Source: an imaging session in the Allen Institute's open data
# In a still mouse, the shallowest VIP cells fall silent for seven pictures out of eight

Just under the surface of one mouse's primary visual cortex, a group of inhibitory neurons spent most of an hour almost silent while familiar photographs flashed in front of the animal. For one of the eight photographs they came alive and burst together, 28 times as active as for the other seven. It would be natural to call them tuned to that picture. But they burst in much the same way when the flashes ended and the screen stayed blank. Their favourite picture may simply be the one that failed to shut them down.

These were VIP interneurons, a class best known for becoming active when an animal runs or is aroused. This mouse hardly ran, which exposed what the cells do in a still animal. It also exposed a split by depth. When the mouse briefly roused and its pupil widened, the shallowest cells tended to pause, while cells 150 µm beneath them became modestly more active.

## The circuit and the experiment

VIP cells are named for the vasoactive intestinal peptide they make. Other work has shown that they inhibit somatostatin interneurons, which in turn inhibit the excitatory pyramidal cells. Active VIP cells can therefore lift a brake on the cortex. Somatostatin cells inhibit VIP cells in return, and the two favour opposite stimuli: high-contrast patterns drive somatostatin cells and suppress many VIP cells, whereas faint patterns can drive VIP cells (Millman and colleagues, eLife, 2020).

Here 44 VIP cells were imaged together at three depths, about 11 times a second, through the calcium indicator GCaMP6f. Seventeen "shallow" cells lay at 75 µm, probably in or at the border of layer 1. Fourteen lay at 150 µm and thirteen "deep" cells at 225 µm, both in layer 2/3. A cell counts as active during a calcium transient that stands clearly above noise. Such transients probably reflect bursts of spikes, so a silent cell may still fire a little. ΔF/F is the change in fluorescence relative to baseline.

The mouse, an adult male, earned water by licking when a repeated picture changed. Each picture flashed for 250 ms every 750 ms, with grey in between, and typically repeated for about ten seconds before another took over. About 4% of flashes were omitted. The animal had seen these eight pictures in 46 earlier sessions, but omissions in only one. Five minutes of grey screen came before and after the hour of flashes, and a short repeated film came last.

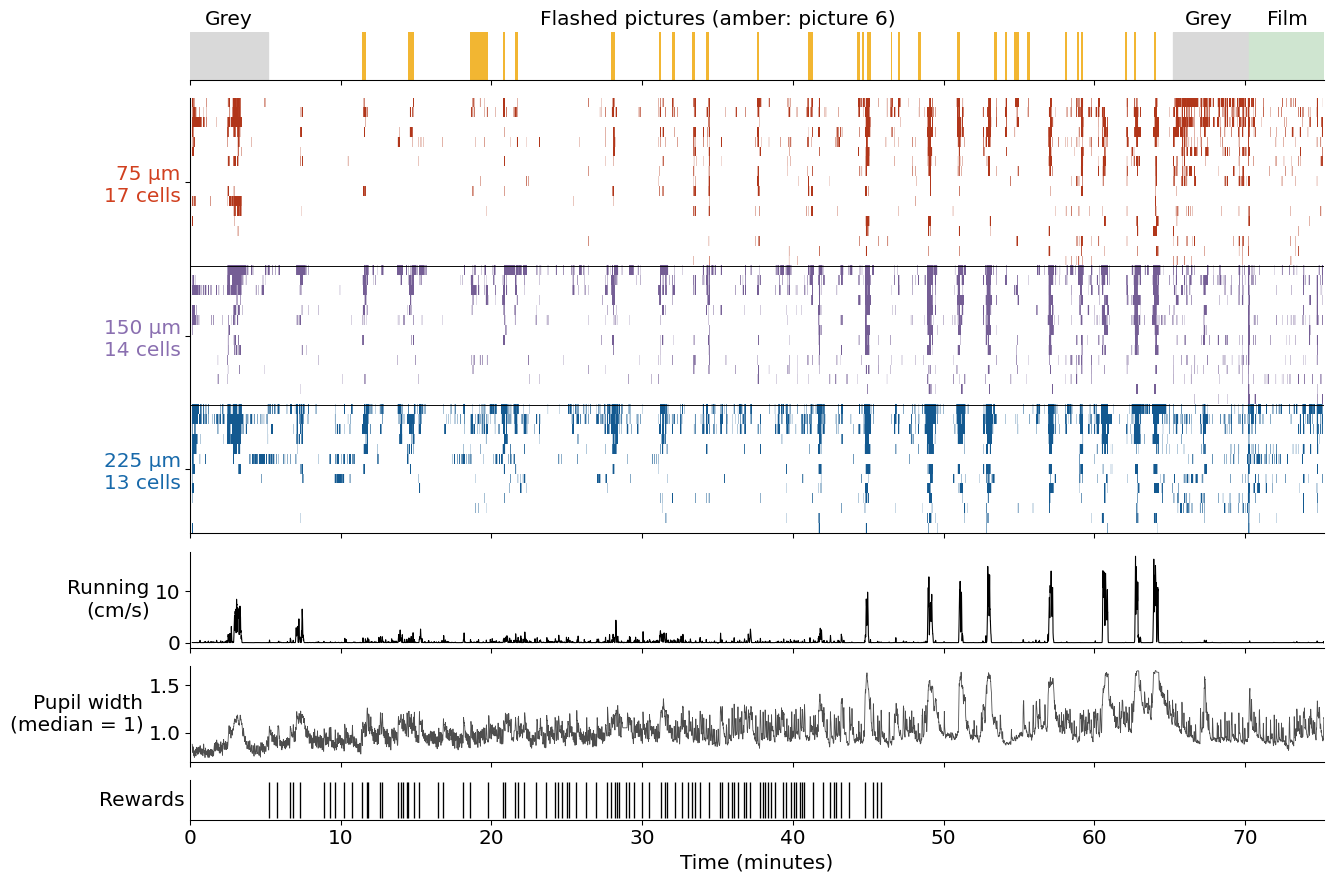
In this overview each row is one cell, coloured when active. The mouse worked for the first 41 minutes of flashes, catching 91 of 113 changes, but it licked on 6 of 17 sham changes and cut 71% of trials short by licking early. Then it quit and ignored the remaining 114 changes. It was still for 85% of the recording and ran for only 4%. All measurements below come from this one session.

## One picture lets the shallow cells burst

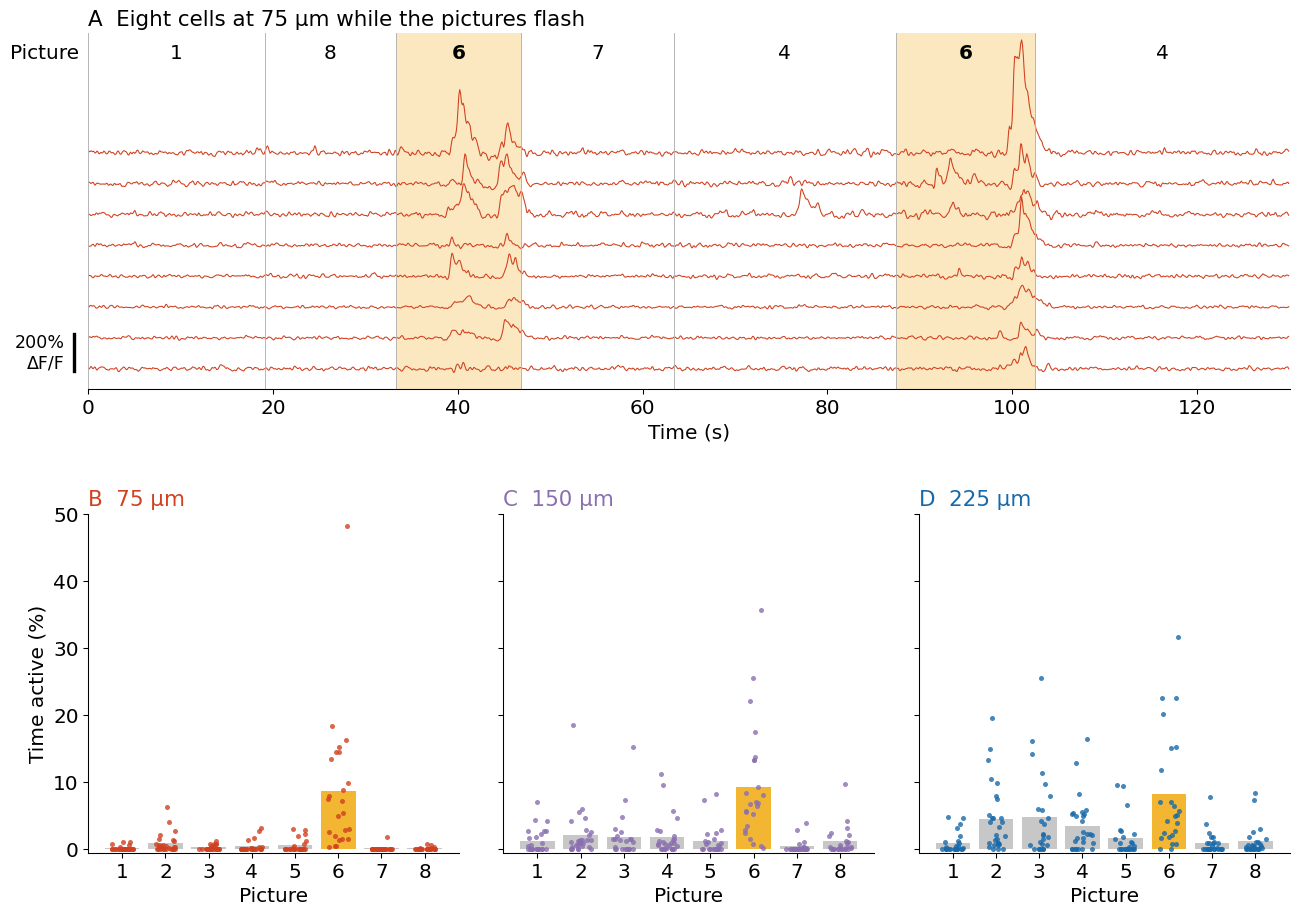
Panel A shows eight shallow cells through seven successive pictures, in a stretch chosen for its clear bursts. In panels B to D each dot is one block of repeats of a picture while the mouse was still, and the bars are means.

The shallow cells were active 8.6% of the time during picture 6 and 0.3% of the time during the other seven. Picture 6 brought at least one shallow transient in all 24 of its blocks, whereas 71% of the other 182 blocks passed without any. It filled a tenth of the time and held two thirds of the shallow transients. Shuffling picture identities among blocks never produced so large a preference in 5,000 tries. Twelve of the 17 shallow cells were individually selective, and all twelve chose picture 6.

The preference weakened with depth, from 28-fold at 75 µm to 7-fold at 150 µm and 3-fold at 225 µm. All three depths were about equally active during picture 6, at 8 to 9% of the time. What differed was how completely the other pictures silenced them. The deep group kept up some activity, mostly during pictures 2, 3 and 4, and three busy cells supplied three quarters of it.

Behaviour does not explain the preference. It held while the mouse worked (8.0% against 0.2%) and after it quit (9.3% against 0.4%). Allowing for pupil size, eye position, licking, brain movement and time in the session barely changed it. It also survived full subtraction of the glow from surrounding tissue. Counting only clear transients does sharpen the contrast, but the shallow cells' mean fluorescence signal still differed 17-fold.

The timing suggests that picture 6 permitted activity more than it evoked it. A shallow cell started only about one transient per 30 flashes of it. Half of those began in the last third of the cycle, late in the grey gap, and only a quarter during the flash. A different picture ended the bursting at once. Across 22 switches away from picture 6, the shallow cells began 91 transients in the three seconds before and 6 in the three seconds after.

The likely mechanism is that most pictures recruit inhibition, plausibly from somatostatin cells, which outlasts the half-second gap. Picture 6 may have little contrast in the part of the visual field that this patch of cortex sees. That is a guess, because the pictures themselves were not available and a weak, slow excitation by picture 6 remains possible. One hint agrees with it. The mouse caught only 7 of 15 changes to picture 6, against 84 of 98 changes to the others, as if this picture were a weak stimulus.

## A blank screen after the task releases the same cells

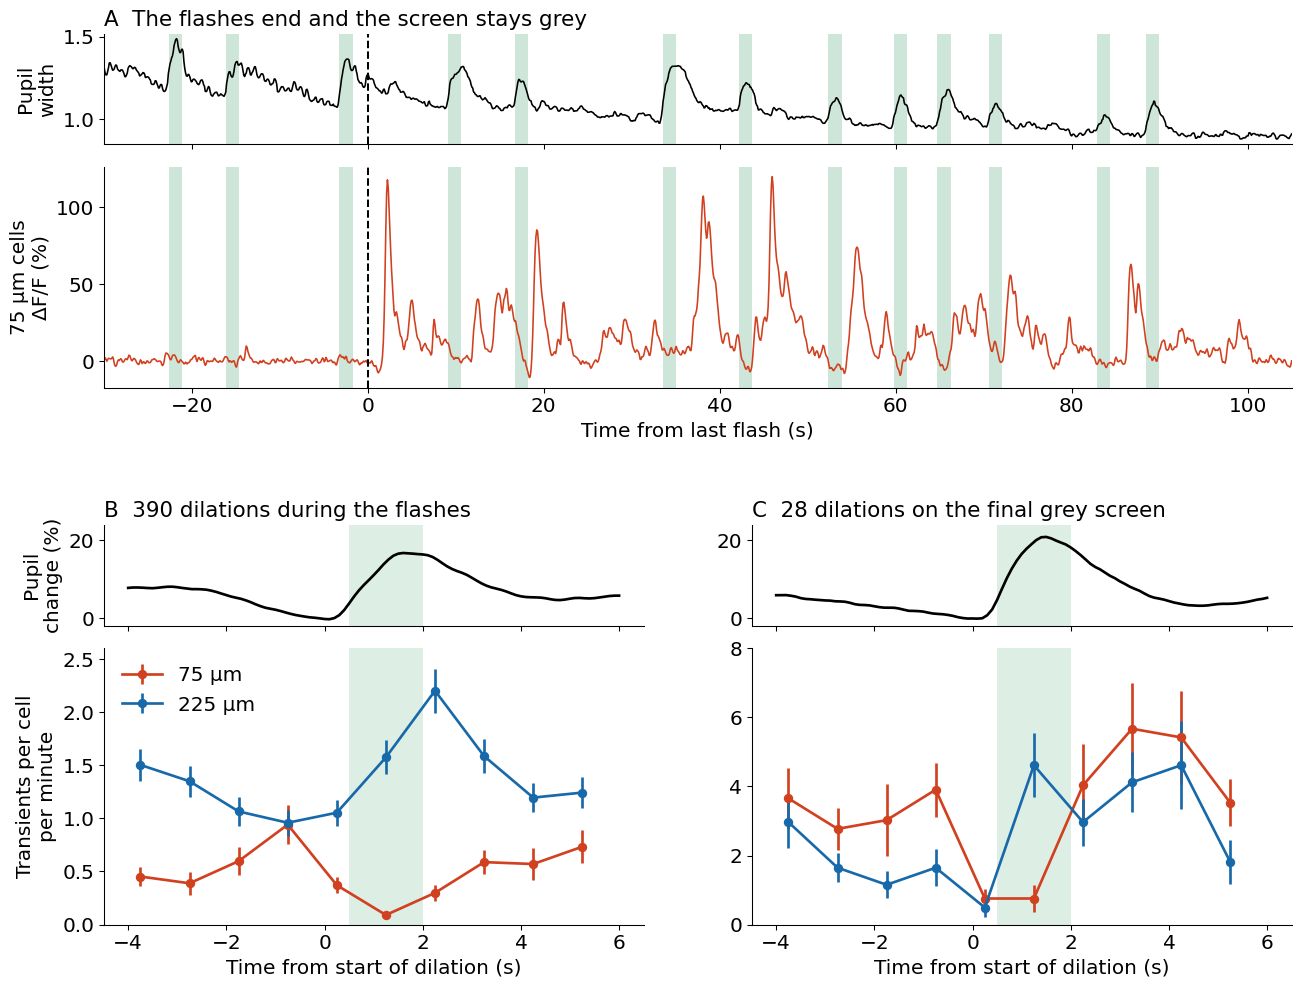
Panel A shows the shallow cells when the flashes stopped for good. About two seconds after the last flash they erupted, and they went on bursting for the whole five minutes of grey. Their active time rose from 1.2% in the last five minutes of flashes to 20% in the first minute of grey, and averaged 11% over the grey period. Sixteen of the 17 became more active. The deep cells changed little, from 3.7% to 5.3%.

For the shallow cells, picture 6 resembled this final blank. Each began on average 3.0 transients a minute on the grey screen, 2.4 during picture 6 and 0.14 during the other pictures. Across all 44 cells, those most active for picture 6 were also those most active on grey, with a rank correlation of 0.74. It remained 0.59 after allowing for some cells simply being busier than others. This is the main evidence that the preference is a release from suppression.

One result goes against the simplest version of that idea. On the identical grey screen before the task, the shallow cells were active only 2.3% of the time, and only 0.2% outside the opening minute and the time around a run. Yet that run activated them as strongly as later runs did. So a blank screen is not enough by itself. Their activity during picture 6 also grew, from 2.7% in the first 20 minutes of flashes to 9.6% thereafter. The cells may rebound from prolonged suppression, or the animal's state may set how much drive they have. The mouse had a smaller pupil during the first grey period and licked 133 times, against 7 times in the last. The shallow cells also brightened over the session, so slow drift may contribute. Drift cannot explain a switch that took two seconds.

## Brief arousal pauses the shallow cells and modestly lifts the deep ones

Even when the mouse was not running, its pupil repeatedly widened by 15 to 20% for a few seconds. These dilations usually came with a lick or a small jolt of the brain, so they mark brief episodes of arousal and movement. Green bands in the figure above cover 0.5 to 2 seconds after each one began. VIP activity is generally reported to rise with the pupil.

The shallow cells did the opposite. During 390 dilations in the hour of flashes (panel B), they began 23 transients where randomly shifted times predicted 80. The cells at 150 µm also slowed, with 88 against 122, but the deep cells began 208 where 168 were predicted. The split reappeared on the final grey screen (panel C), with 11 shallow transients against 35 expected and 37 deep ones against 22. Each of these differences was unlikely by chance (p below 0.005). On grey, the shallow cells' mean signal collapsed from 13% ΔF/F to almost zero and recovered within about three seconds.

The deep rise was weaker and later than the shallow pause. The deep cells' mean signal exceeded its usual level only after two seconds, mainly when the mouse also nudged its running wheel. On grey they too dipped for the first second.

The pause did not need licking. In dilations without a lick, the shallow transient rate was still about two thirds below expectation. A slip of focus is an unlikely cause, because the resting fluorescence of inactive shallow cells moved by less than 1% at those times. During the flashes, shallow transients nearly doubled just before a dilation, but the pause also occurred without that lead-in. It was not detectable, however, in 31 dilations during the film.

Rewards fitted the same pattern. In the two seconds after water arrived, 23 cells became less active and only 3 more so, and the deep cells rose only two to four seconds after the reward. Unrewarded licks lowered about as many cells, so the dip is not specific to reward. Some cells brightened for an instant at the first lick, but this coincided with a jolt of the brain and cannot be trusted as firing. In mice learning an auditory task, rewards activate most VIP cells across the cortex, though more slowly in visual cortex (Szadai and colleagues, eLife, 2022). In this well-practised mouse, the shallow cells showed no such response.

A possible mechanism is that brief arousal excites both the deeper VIP cells and some other interneuron that inhibits the shallow ones. Layer 1 interneurons and somatostatin cells are candidates. The two depths may also hold different cell types. A molecularly distinct VIP type, provisionally assigned to layer 1, is known to be less active during running, unlike other VIP cells (Bugeon and colleagues, Nature, 2022). The match is poor, though, because most shallow cells here were excited by running.

## Running overrides the silence

The mouse made nine sustained runs of 12 to 28 seconds, seven of them after its last reward. Running recruited 35 of the 44 cells, including 14 of the 17 shallow ones, and raised the population's active time from 2.7% to 33%. The 4% of the session spent running held 28% of all active time.

During running the shallow cells were active for every picture. They reached 29% for picture 6 and 14 to 35% for the rest, although these figures rest on only two and a half minutes of running. The pupil was then at its widest, so a wide pupil as such does not silence them. A brief stir and a sustained run are different events for this circuit. Running probably supplies enough excitation, perhaps through acetylcholine, to overcome the inhibition that dominates in a still animal.

## An omitted flash gives a reliable average but an unreliable signal

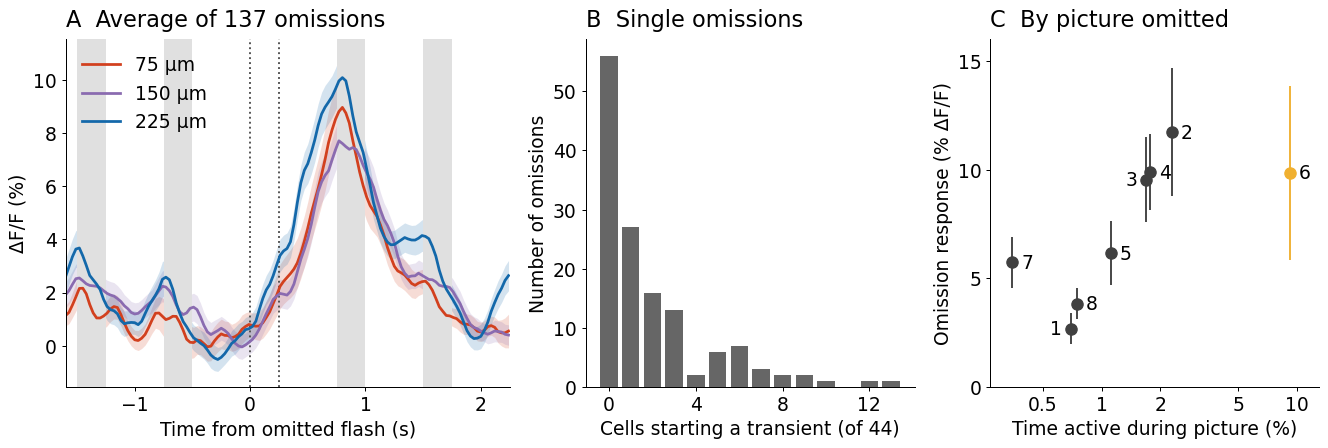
With familiar pictures, VIP cells are known to ramp up between flashes and to keep climbing when a flash is omitted (Garrett and colleagues, eLife, 2020). These cells did so too. In panel A, grey bars are flashes and dotted lines mark the missing one. Forty of the 44 cells responded on average. The population rose by 7% ΔF/F, similarly at all three depths, and turned down as the next flash arrived (response sizes leave out one cell with an unreliable baseline). The response persisted after the mouse quit the task, and it was three to four times larger in the 13 omissions that fell during running.

The ordinary ramp between flashes was strongest in the deep cells, at 1.6% ΔF/F against less than 0.5% at the other depths. It was detectable in 8 of the 13 deep cells and a minority of the rest. Half a second of grey was apparently enough for deep cells to recover from a flash. Shallow cells mostly needed the longer gap of an omission.

Single omissions looked very different from the average (panel B). In the still mouse, the median omission started a clear transient in just one of the 44 cells. Forty percent started none and left only a faint rise of about 2% ΔF/F. The largest started transients in 13 cells. A typical cell answered clearly on fewer than 3% of omissions, and the most dependable on 23%.

The response also seemed to depend on which picture was missing (panel C). It was 3 to 6% ΔF/F for the four pictures that kept the cells quietest, and 10 to 12% for the other four. This rests on only 13 to 25 omissions per picture (p = 0.03), and the value for picture 6 is especially uncertain. A signal that merely flags a missing flash should be similar for every picture. Recovery from an inhibition whose strength depends on the picture explains the pattern simply, although it does not exclude an expectation of that particular picture.

## Activity is sparse, and shared more by depth than by distance

The median cell produced 0.8 transients a minute, with a range from 0.1 to 5.6. The median transient lasted 1.2 seconds and peaked at 84% ΔF/F. The 8% that lasted longer than five seconds made up 40% of all active time. While the mouse sat still in front of the flashes, all 44 cells were silent at once for two thirds of the time.

Occasionally many cells became active together. On 21 occasions in the still mouse, about ten or more cells rose within half a second, which never happened when their records were shifted against each other. These bursts drew in 41% of the shallow cells on average and 16% of the deep ones. Twelve occurred during the flashes, eight of them during picture 6.

In the still mouse, cells at the same depth had a mean correlation of 0.21, against 0.19 for cells 75 µm apart in depth and 0.12 for cells 150 µm apart. Sideways separation mattered little: 0.19 for pairs within about 100 µm and 0.17 for pairs more than 200 µm apart. Once picture 6, omissions and the periods without flashes were set aside, the weak remaining correlation did fall sideways, from 0.08 to 0.05. Cells lying nearly above one another correlated at 0.30 at most, so they were unlikely to be one cell seen twice. The pattern suggests that the strongest inputs spread widely sideways and change gradually with depth.

Silence did not mean indifference to vision. All but a handful of cells responded to the flashes, picture identity, omissions or the repeated film, which 34 of the 44 followed.

## What this suggests about the circuit

In this mouse, VIP cells did not act as one arousal signal. The deep cells followed the flash rhythm and rose modestly after brief arousal and movement. The shallow cells behaved like a group held below threshold by most pictures and by brief stirs of the animal, which could burst together when that hold was lifted or when running overwhelmed it.

If the shallow cells disinhibit pyramidal cells as other VIP cells do, they would raise the sensitivity of the cortex in bursts when visual input is weak or absent. That function is a guess, since no other cell type was recorded and each depth was sampled by one small field. It makes a testable prediction. Picture 6 should be the weakest driver of somatostatin cells in this patch of cortex, and lowering the contrast of any other picture should make it a favourite too.

